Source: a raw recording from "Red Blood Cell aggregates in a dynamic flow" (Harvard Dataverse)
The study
The authors developed an automatic method to detect red blood cell aggregates in microfluidic flow. Human cells in their own plasma are entrained and sheared by a second fluid stream. The collection covers two samples (#6 at 23 °C, #11 at 37 °C), three hematocrits and five flow rates, one recording each.

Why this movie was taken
It is the sample #6 recording at 5% hematocrit, 10 µL/hr, 23 °C (listed shear rate 5.6/s). It is transmitted light, 20X, cropped to the blood layer (entraining fluid above, wall below, both inferred). Only the authors' processed version exists: grey image with their detection tinted on top. Colour is not a stain or an identity; it codes detected size in each frame: blue small, green medium, red large (order inferred, limits unknown). Small black circles appear to mark centroids. Touching or overlapping cells may be tinted as one object, so a colour change need not mean binding or break-up. Motionless specks are probably dirt. Flow is right to left (inferred). 60 frames, 0.125 s apart as listed, 0 to 7.4 s, subsampled from 160 frames/s; about 0.54 µm/pixel (inferred). Time since flow onset is unknown; no stimulus is recorded.

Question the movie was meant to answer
What sizes of cells and aggregates are detected under this flow condition, and how do they move and change, if at all?

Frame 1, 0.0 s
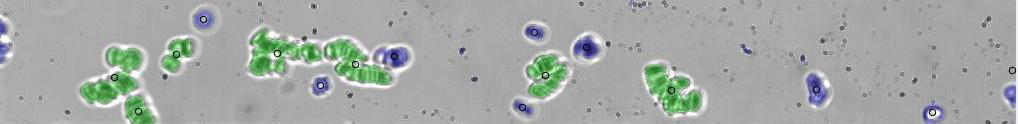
These are human red cells suspended in their own plasma, drawn along a microchannel by a faster neighbouring stream that shears the blood layer. Red cells are flexible biconcave discs that carry a negative surface charge, which keeps them apart. In other work, fibrinogen and other large plasma proteins overcome this repulsion, by bridging or depletion, and hold cells face to face in coin-like stacks called rouleaux. The attraction is weak and reversible: low shear brings cells together and lets stacks persist, whereas stronger shear pulls them apart. The recording tests where that balance lies at a gentle 5.6/s and 5% hematocrit.

The cells are already substantially aggregated. Several clusters show the regular cross-banding of stacked discs, and some stacks join at angles into branched clumps, consistent with side attachment as well as end-to-end growth. About seven objects fall in the detector's middle size class, roughly ten in the small class and none in the large. Many small ones look like single cells, seen at different orientations. A chain of touching stacks about 80 µm long is divided between detections, so object counts need not equal physical aggregates. The specks between cells are probably dirt. One frame cannot show whether aggregates are growing or breaking.

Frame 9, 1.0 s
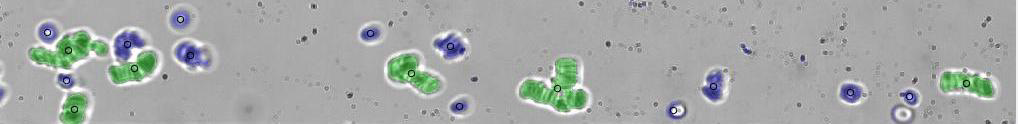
The shear is reorganising the aggregates: weak contacts between neighbours give way, while the banded stacks mostly hold. The long chain separates within about half a second into a leading clump, a middle pair of stacks and a trailing small object, and a single cell later parts from the leading clump. Probably these junctions had little face-to-face area to resist shear. Some could have been overlaps at different depths, so the chain may never have been one aggregate.

Cells travel at very different speeds, roughly 13 to 140 µm/s. A slow single cell near the entraining side and a fast one near the wall suggest that depth matters as well as distance from the wall. This mismatch produces encounters: a fast doublet reaches a clump whose upper part is separating from its lower stack, whereas a small cell meets another aggregate and is left behind.

Two aggregates unfold without breaking, one from compact to bent and the other into a three-armed form, so their joints appear to flex. A straight rouleau about 29 µm long has entered upstream.

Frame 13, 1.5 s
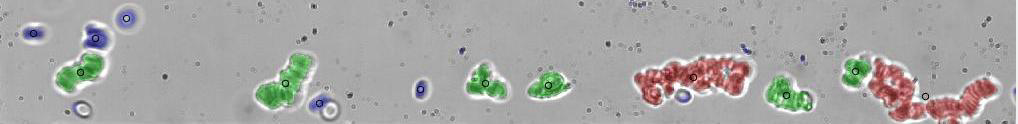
Contacts within the stacks outlast the gentle shear up to about 1.4 s: the upstream rouleau bows without losing its banding. Cells probably slide slightly against each other while staying attached. The three-armed aggregate travels at about 60 µm/s and changes from a three-armed form towards an L, as its small rear arm is drawn in beneath the upright stack, so its joints again flex without parting. The slow cell near the entraining fluid keeps to about 13 µm/s.

The frame at 1.5 s is out of sequence and does not show what the cells do next. The slow cell lands about 24 µm ahead of its 1.4 s position, which at its steady speed is nearly 1.9 s of travel, and the other recognisable objects are displaced to match. The view therefore belongs about 1.8 s later. Its two large-class aggregates, each about 60 to 70 µm long, had not reached this stretch of channel at 1.5 s, so their sudden presence is neither growth nor rapid arrival. What becomes of the bowed rouleau between the two views cannot be read from this pair of frames.

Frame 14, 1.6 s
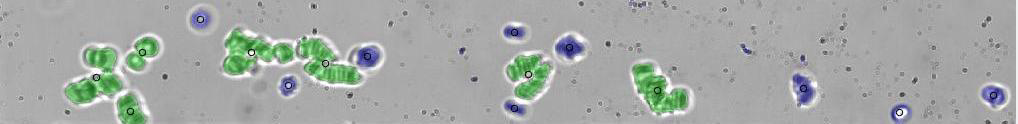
The red cells show nothing new here, because this frame repeats the view already seen at 0.1 s. Each cell, stack and clump is back in its earlier place and form: the V of two joined rouleaux, the train of touching stacks about 80 µm long, the slow cell near the entraining fluid and the smaller objects upstream. No flow could return every cell to the same position and orientation, so this is a duplicate and not a fresh set of cells carried in.

The apparent loss of both large-class aggregates is therefore not break-up, and the return of the long train is not re-aggregation. The true state of the suspension at 1.6 s is missing, and no rate can be read across the steps into or out of this frame. The one thing it confirms is the starting condition: banded rouleaux and angled joints were already present when the recording began.

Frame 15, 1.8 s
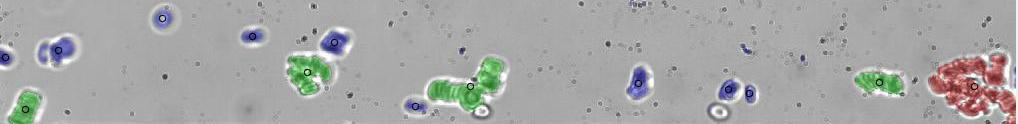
The shear carries the joined rouleaux along without breaking them. Compared with 1.4 s, the last usable view, every mobile cell has moved by about 0.4 s of travel at its earlier speed, so the flow is continuous and no cells have been replaced. The three-armed aggregate moves at about 60 µm/s, now as an L of a lying and an upright stack, both still banded. It began the recording as a V, so over 1.8 s its joint has flexed through several forms without parting, which suggests real adhesion.

The two-stack clump downstream folds into a more compact form while moving at about 75 µm/s. A small cell behind it runs slightly faster, at about 85, and closes on it, though contact and overlap look alike. Two ring-like cells near the wall run at about 135 µm/s, and one has reached the joint of the L. They are probably out of focus and mostly go undetected, so small objects are undercounted.

Upstream, a large-class, gapped network at least 40 µm across enters already assembled, probably side-branched rouleaux, behind the bowed rouleau, which still holds together.

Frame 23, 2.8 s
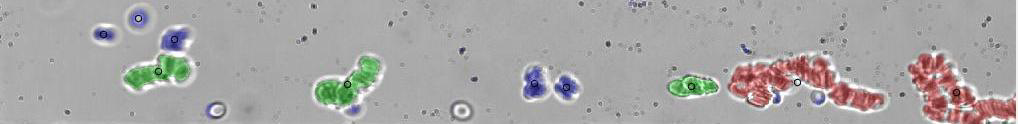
The network of rouleaux yields mainly by unfolding: over about 1 s the compact, gapped aggregate opens its loop into an arch trailing a banded stack. It also catches the slower bowed rouleau ahead, which had been moving at about 60 µm/s, so the roughly 80 µm assembly now in view may include adhesion or mere overlap. A narrow clump leaves the assembly's front, clearing it by about 6 µm at 2.8 s and moving at nearly 150 µm/s against about 95 for the arch, so it was probably passing. Downstream, the compact clump opens into two end-joined stacks within about 0.4 s and then holds that form. Opposed drag probably swings the arms about adhesive joints without exceeding face-to-face adhesion.

Encounters need not bind. A cell moving at about 80 µm/s brushes past the slow one at 13 µm/s and leaves it behind. The ring-like cells run at about 140 µm/s past rouleaux without being captured, probably at another depth.

Steady speeds show that this stretch is continuous. Cells toward the wall mostly move faster, and arms here swing in the matching sense. Another large aggregate arrives upstream, already assembled.

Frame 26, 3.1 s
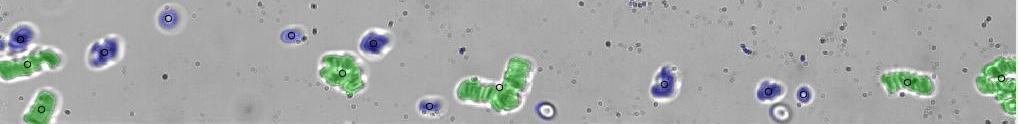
The large network starts to give way at a joint between stacks, while the face-to-face contacts hold. From 2.8 to 3.0 s the arch runs at about 95 to 100 µm/s and its trailing rouleau at about 80 µm/s, and a narrow gap of about 4 µm opens between them as both keep their banding. This qualifies my earlier emphasis on unfolding: a narrow joint can flex, then probably part, although an overlap pulling apart would look similar.

Small neighbours exchange partners. One cell emerges ahead of a slower clump just as another closes on it from behind, so the detected sizes change without proving binding. A slow cell beneath the downstream bent rouleau falls behind it.

The frame at 3.1 s is out of order and says nothing about the suspension at that moment. It shows the slow cell about 19 µm upstream of its 3.0 s position, the L-shaped aggregate intact and the large network only just entering, a state that fits about 1.5 s, between the views at 1.4 and 1.8 s. Its lack of large-class objects is therefore neither break-up nor a new population. It does fill in the missing moment: the L-shaped aggregate and the bowed rouleau passed through it unbroken.

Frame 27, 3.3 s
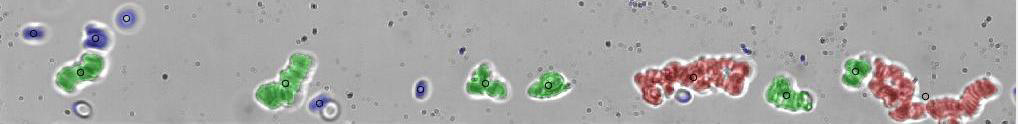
The network has now let go of its trailing rouleau. Taken from 3.0 s, the motion is continuous: in 0.25 s the slow cell advances about 3 µm and the ring-like cells about 35 µm, as their steady speeds require. The plasma gap behind the arch has widened from about 4 to 12 µm, and the freed rouleau folds from about 28 to 23 µm long. A joint between stacks has thus parted, or an overlap has ended, while the network itself stays together, now a lumpy body about 62 µm long around a small gap.

The second large-class aggregate is the one that was entering upstream. It is bent, with banded arms. A small clump at its front is counted separately, with only a narrow seam between them.

Downstream, the angled aggregate keeps its bent form at about 65 µm/s. The small slow cell it had overtaken, at about 30 to 35 µm/s, now trails it beside the wall. A ring-like cell arriving at about 140 µm/s lies next to that slow cell, so the two met by overtaking and did not travel together.

Both larger sizes are explained by aggregates carried in from upstream, not by growth in view.

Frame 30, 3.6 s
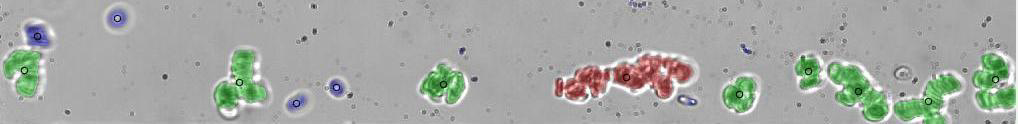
The shear stretches the leading network at its looser junctions while most banded stacks hold. It lengthens from about 63 to 74 µm as its internal gap closes, so its branches probably swing into line. The rouleau it shed falls farther behind, with the plasma between them widening from about 12 to 19 µm as the rouleau folds into a compact form, so that separation is lasting. The trailing aggregate also closes its loop and is divided at a narrow neck by 3.5 s. A slight gap was already visible there and widens by only a few µm as the two parts travel at similar speeds, so this may be a weak joint parting or simply a changed detection, not clear fragmentation.

Downstream, the angled pair opens into a three-armed form. A ring-like cell slides past it at about 140 µm/s, and another small cell emerges ahead of a slower clump, so their overlaps were not lasting adhesion. Between these, the fast, narrow clump that left the network's front catches a slower aggregate and is counted with it, though binding remains unproven. The slow cell behind the three-armed aggregate keeps to about 30 µm/s and is left behind.

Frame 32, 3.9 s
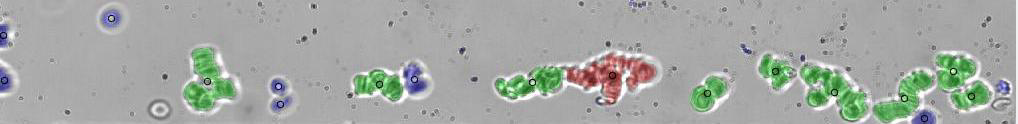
The shear keeps drawing out the large network at its loosest junction, while the banded stacks on either side hold. The network lengthens from about 73 to 86 µm in 0.25 s, because its leading part runs at about 110 µm/s and its rear at about 80 µm/s. They still touch at the neck, so their separate counting is not yet break-up. A short side stack swings down from the rear part, probably about an adhesive joint, and a small, fast cell brushes past it uncaptured.

Downstream, the clump in which a fast object had overtaken a slower one lengthens from about 24 to 39 µm. A front portion runs ahead at nearly 140 µm/s and a slower piece trails, which favours passing overlap over lasting capture, although a weak contact may have parted. A ring-like cell likewise emerges ahead of the three-armed aggregate, which barely changes shape. Upstream, the entering clump is now counted as two, but its stacks remain close together and move at similar speeds.

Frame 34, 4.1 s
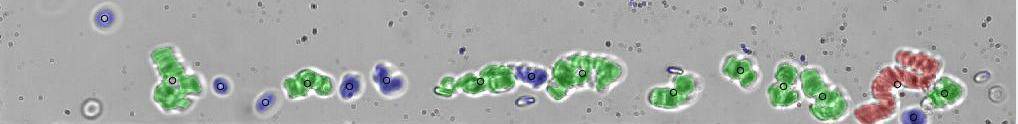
The shear is now separating loosely joined pieces rather than cells within stacks. Downstream, the lengthening clump divides by 4.1 s: its front runs at about 140 µm/s, a small rear piece at about 90 µm/s, and clear plasma opens between them. Either a weak junction yielded or an overlap ended. The large network lengthens from about 86 to 100 µm. It is counted as three because a narrow banded link stretches between its parts, but no clear gap shows, so break-up is still unproven.

Aggregates also meet. Upstream, a clump at about 80 µm/s closes on a bent, banded rouleau whose leading end moves at about half that speed; they are now counted as one large-class object, possibly adhesion or just overlap.

The three-armed aggregate's upper stack tips downstream, opposite to the wall-side swing noted earlier, while an object against the wall crawls at about 25 µm/s. My “faster toward the wall” rule is therefore too simple; depth probably matters.

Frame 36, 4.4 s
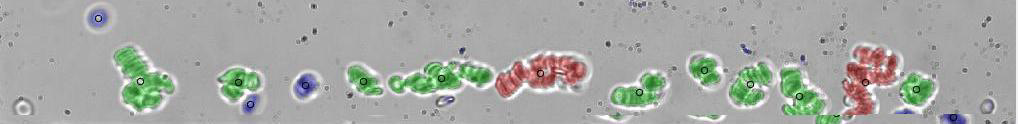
The shear keeps drawing out the large rouleau network while slower and faster cells mostly pass without binding. The network lengthens from about 90 to 105 µm as a short side stack swings forward. The front and link run at about 115 µm/s and the rear's trailing end at about 70. A thin, pale seam now marks the junction between link and rear, a possible beginning of separation. My earlier 100 µm included a thin, fast cell at its tip, which has now moved ahead to a smaller object. The rear's large classification may likewise include a fast cell passing over it, where a pale slit lies.

Downstream, a clump at about 145 µm/s overtakes a slow cell at 30 µm/s, is briefly counted with it, then leaves it behind, favouring overlap.

Upstream, the clump that joined the bent rouleau keeps its own pace of about 80 to 90 µm/s and moves over the rouleau's upper end, which runs at about 65, while the rouleau turns more upright. The pair may be pivoting about a flexible contact, or one may be sliding past the other. Fragments along the wall edge look like image tearing, not new break-up.

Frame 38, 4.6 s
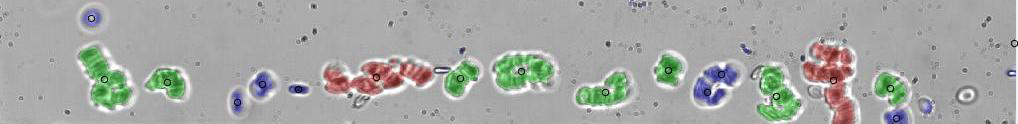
The large rouleau network now separates at its loose junctions, while the face-to-face stacks hold. The pale seam seen earlier opens into about 6 µm of plasma, and a banded stack moving at about 100 µm/s leaves the rear clump, which moves at about 68, opening a gap of about 8 µm. This is the clearest parting here, though release of overlapping pieces remains possible. The new large-class object is not growth: the link gains on the slower front piece and is counted with it, and together they shorten from about 77 to 58 µm.

A thin cell emerges between the separating parts, probably the one seen as a slit in the rear clump; that match implies about 260 µm/s, plausible at another depth. Another emerges ahead of the front. Neither is captured.

Upstream, the large aggregate's lower rouleau swings upright and runs unbroken to the wall edge, confirming the earlier tearing. A nearby clump is now split in two by detection at a narrow seam, without clear separation.

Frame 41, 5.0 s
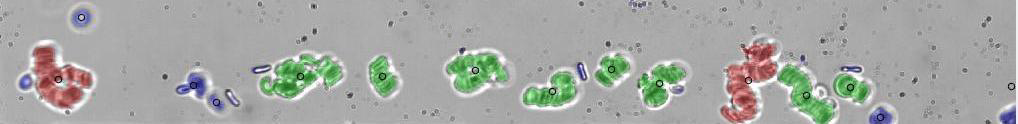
The rouleau network's separation is now clear. Plasma between the leading banded stack and the slower rear clump widens from about 8 to 26 µm, while both hold their form. The front network stays joined but compacts from about 58 to 44 µm, because its rear end (about 125 µm/s) gains on its tip. It falls to middle class without visible break-up.

Downstream, a clump at about 135 µm/s overtakes a branched rouleau at about 70. They are counted as one large object, yet the clump does not slow on contact, so overlap or sliding is as plausible as adhesion. Three small cells likewise converge into one middle-class detection, then the faster two pass the slowest.

Upstream, shear tips the long rouleau, its upper end outrunning its end near the wall. Detection now pairs its former partner clump with the bent stack ahead; only a narrow seam shows, so its joint may be weakening. The clump split by detection earlier is again counted whole, confirming that it had not broken.

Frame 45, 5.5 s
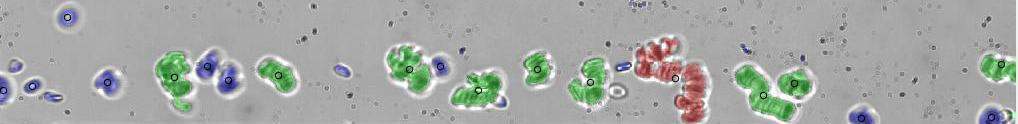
The front network now gives way at another loose junction, while its leading clump stays together. Its rear piece parts at 5.1 s, overlaps again at 5.3 s, then trails across a gap of about 3 µm; by 5.5 s that piece is itself counted as two small objects. Release of overlapping cells could look similar. The clump's new “tail” is probably a slow cell, at about 38 µm/s, being overtaken.

Single cells at about 220 to 260 µm/s pass large aggregates uncaptured. One thin cell goes behind or over the rear clump and emerges ahead at unchanged speed, which supports travel at another depth.

Upstream, the four-lobed clump leaves the long rouleau it had met at about 4.0 s: the seam between them opens to about 8 µm by 5.1 s and 17 µm by 5.5 s, as the clump runs at about 110 µm/s and the rouleau at about 45. The clump is now counted with the stack ahead, with which it forms an elbow; that stack's wall end moves at about 50. Banding persists in both rouleaux. The large class has thus been kept up by a change of partners, not by one aggregate holding. The exiting clump slows to about 90 µm/s against the branched rouleau, which favours real contact; its smaller class reflects cropping.

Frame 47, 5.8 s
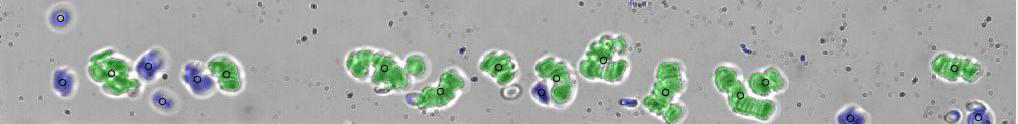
The four-lobed clump now leaves the second rouleau it had reached, the one beside the wall, so the elbow seen at 5.5 s was a contact of only about half a second. Clear plasma opens to about 8 µm at 5.6 s and 17 µm at 5.8 s, while the clump runs at about 115 to 120 µm/s and the rouleau at about 55. Both moved at nearly those speeds while touching, so the contact held the clump back little if at all. A weak contact yielding and an overlap ending between bodies at different depths both fit; fracture of an established joint is not shown. Banding persists on both sides. The loss of the large class here reflects two moving bodies drawing apart.

Downstream, the clump leaves its slow “tail” cell behind, confirming overtaking. The two small pieces behind it also separate, at about 125 and 65 µm/s, and the slower is caught by a following clump, with binding unproven. A ring-like cell passes the branched aggregate at about 230 µm/s uncaptured. That aggregate folds and is counted as two without a clear gap.

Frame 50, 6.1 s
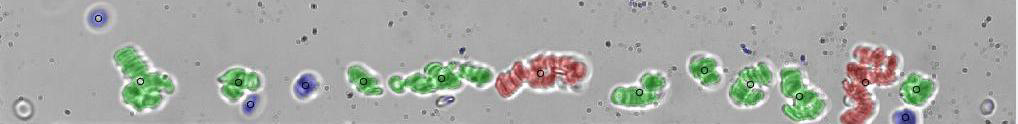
The separation of the clump from the wall-side rouleau proves lasting. Until 6.0 s the clump keeps running at about 115 to 120 µm/s and the rouleau at about 55, so plasma between them widens from about 17 to 30 µm while both hold their form. The clump closes to within about 3 µm of a slower branched aggregate ahead, which moves at about 80 µm/s, showing how the same velocity differences that separate pieces also create encounters.

Further downstream, a compact aggregate opens into two stacks joined at a narrow neck, probably by swinging about its joint. It runs at about 90 µm/s and leaves behind a round cell moving at about 50, which a following clump then overlaps. The cell was thus at most weakly held. Upstream, an angled rouleau and its neighbour merge into one detection, with binding unproven.

The frame at 6.1 s repeats the view already seen at 4.4 s, with the same cells in the same places and the wall edge shown untorn. Its two large-class aggregates therefore neither formed nor arrived now, and the true state of the suspension at 6.1 s is missing.

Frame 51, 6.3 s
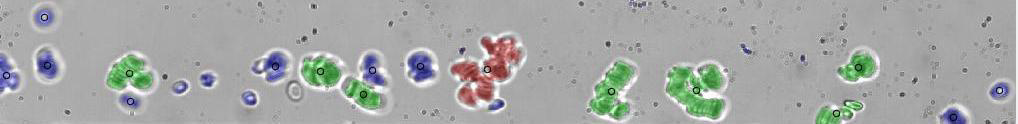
A large-class aggregate has appeared by two moving bodies meeting in view. Taken from 6.0 s, the motion is continuous: the slow cell beside the entraining fluid has advanced about 4 µm, as its speed of about 17 µm/s requires. The four-lobed clump, last seen about 3 µm behind the slower branched aggregate, has now reached it, and the pair is counted as one object about 37 µm long. This is the clearest case here of size rising by encounter, but one view cannot tell adhesion from overlap.

Downstream, the two stacks joined at a narrow neck have parted since 6.0 s: the front one, moving at about 100 µm/s, is now clear of the rear one, at about 85. The angled stack farther ahead remains joined. The round cell overlapped earlier again shows separately.

More small-class objects accompany about seven middle-class ones, partly because fast single cells are passing through. Near the wall, two thin cells passing a slow one are counted with it as middle class. Upstream, the slanted rouleau keeps its banding, and the long rouleau with its neighbour curls around a plasma-filled cleft, so stacks and angled joints persist at this shear.

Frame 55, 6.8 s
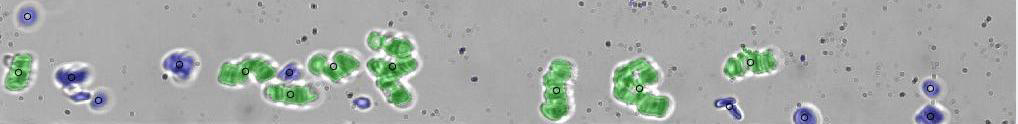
The two aggregates that met at about 6.3 s stay in contact but do not move as one body. The upper, four-lobed clump still runs at about 115 µm/s and the lower, branched one at about 70 to 80, much as before they met, so the pair turns into a more upright chain as the clump travels over its neighbour. If they adhere, the contact is weak enough to slide; overlap at different depths is equally possible. The pair is counted as middle class by 6.8 s, but no piece leaves. A small cell passes its lower end at about 145 µm/s uncaptured.

Downstream, the angled aggregate opens and parts at its bend around 6.5 s. Its banded leading stack runs at about 110 µm/s and the rear piece at about 75, leaving about 12 µm of plasma between them, though release of an overlap remains possible. Single cells pass these pieces at about 180 to 250 µm/s.

Upstream, the curled aggregate closes its cleft into a small pore, so its arms now touch or overlap. A round cell drops behind one small clump and is caught by the next, with binding unproven. The slow cell beside the entraining fluid moves at about 17 µm/s.

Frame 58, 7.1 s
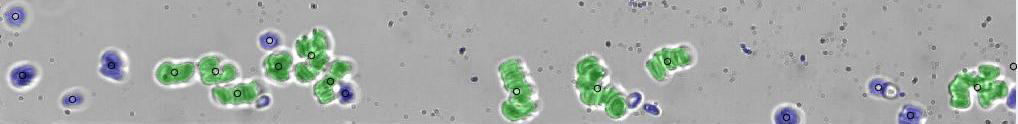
The four-lobed clump is now drawing away from the branched aggregate beneath it, while the stacks in each hold together. The clump runs at about 125 µm/s and the branched part at about 85, close to their speeds throughout contact. By 7.1 s they are counted separately, but only a narrow seam of about 3 µm shows, so parting is not yet complete; the large class at 7.0 s lasted one frame and is not growth. I took the round cell at its upper tip for part of it, but that cell emerges ahead at a steady 150 µm/s, favouring passage or weak attachment.

The upright rouleau tips downstream unbroken, its upper end outrunning its wall end (about 73 against 50 µm/s). The curled aggregate likewise swings open, losing its pore, probably about flexible adhesive joints. Two thin, touching cells part slightly, then reach its rear together.

Along the wall, two round cells crawl at only 25 to 30 µm/s, one left behind by its neighbour. Another aggregate enters already assembled.

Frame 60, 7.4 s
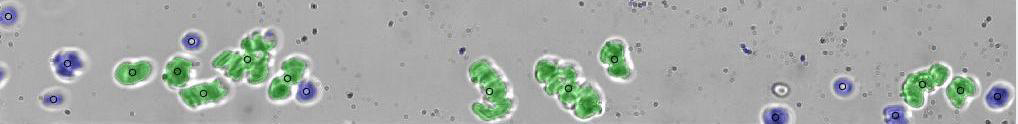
The four-lobed clump now moves clear of the branched aggregate it met about a second earlier. It runs at about 120 µm/s against about 85 for the branched part, and about 4 µm of plasma separates them. Since the clump kept its speed through the whole contact, this is better read as the end of a passing overlap or sliding contact than as break-up of one aggregate. The clump has already closed on a slower one ahead and is counted with it, so one velocity difference both separates and gathers; binding is unproven. The round cell runs on ahead at about 165 µm/s, so it was passing.

The curled aggregate is drawn into a slanted chain, its upper end at about 90 µm/s and its lower end near 60. Two thin cells disappear against it, captured or merely overlapping. The upright rouleau bows into a C unbroken. Upstream, the newly entered arch divides at a narrow junction, its front at about 94 µm/s and its rear at about 72, but clear separation is not yet shown.

A ring-like cell passes another at about 230 µm/s uncaptured.

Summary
Human red cells in plasma stick weakly face to face, in other work through fibrinogen and similar large proteins, and the flow tests those contacts. From 0.0 s the suspension already holds banded rouleaux, some joined at angles into branched clumps. Cells and aggregates travel at about 13 to 260 µm/s, so neighbours both meet and part. Aggregates mostly bend, swing or unfold first: a large network that entered by 1.8 s opened into an arch by 2.8 s. Loose junctions then yielded while most stacks kept their banding. The network shed its trailing rouleau from 3.0 s (about 19 µm apart by 3.6 s), stretched from about 62 µm at 3.3 s to about 100 µm, parted again near 4.6 s and stood 26 µm apart by 5.0 s. Meanwhile one four-lobed clump met and left three neighbours in turn, at about 4.0–5.1, 5.0–5.6 and 6.3–7.4 s, without visible slowing. The recording is one continuous history with four wrong frames: those at 1.5, 1.6 and 6.1 s duplicate the views at 3.3, 0.1 and 4.4 s, and the one at 3.1 s belongs at about 1.5 s. The frames at 0.25 and 4.4 s are torn.

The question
Partly. Small objects, many apparently single cells, and middle-class aggregates are detected throughout. Large-class objects, roughly 35 to 100 µm long, come and go: none at 0.0 s, two at 2.8 s, one at 4.1 s, none at 5.8 or 7.4 s. Two entered already assembled; others arose when moving bodies met in view, as at 4.0, 5.0 and 6.3 s, and were lost when they drew apart. Lasting growth is not shown, because contact, overlap and shared detection look alike. Class changes are therefore unreliable evidence of binding or break-up; at 4.1 s one connected network is counted as three. Aggregates also rotate, unfold, stretch and separate, most clearly in the network at 3.0–3.6 and 4.6–5.0 s. A single recording with cropping and undetected ring-like cells cannot measure a shear effect; in a related two-fluid study, aggregate size at 5% hematocrit depended little on shear rate (PMC6053157).

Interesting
1. Junctions between stacks part while face-to-face stacks survive, as in the network. Small contact area may be one reason, but work on cell pairs in plasma reports that the force needed can rise as contact area shrinks (PMC9763627), so the direction of pull may matter more. Fairly confident of the pattern, not the cause. Test: pull end-to-end and side junctions apart with optical tweezers, varying fibrinogen.

2. The four-lobed clump sped up smoothly from about 80 to 120 µm/s through three contacts, including the elbow that opened at 5.6 s. Such partings look more like passing overlaps or sliding contacts than fracture of established joints. Moderately confident; weak adhesion is not excluded. Test: depth-resolved recording of encounters, comparing speeds before, during and after contact, with and without fibrinogen.

3. Some ring-like or thin single cells travel at about 140 to 260 µm/s past aggregates uncaptured, while one cell beside the entraining fluid crawls at 13 to 17. Cells probably occupy different depths, so many encounters seen in projection may not be collisions. Moderately confident about depth; whether single cells and aggregates segregate by depth is a guess. Test: three-dimensional holographic tracking with flow-profile measurement.

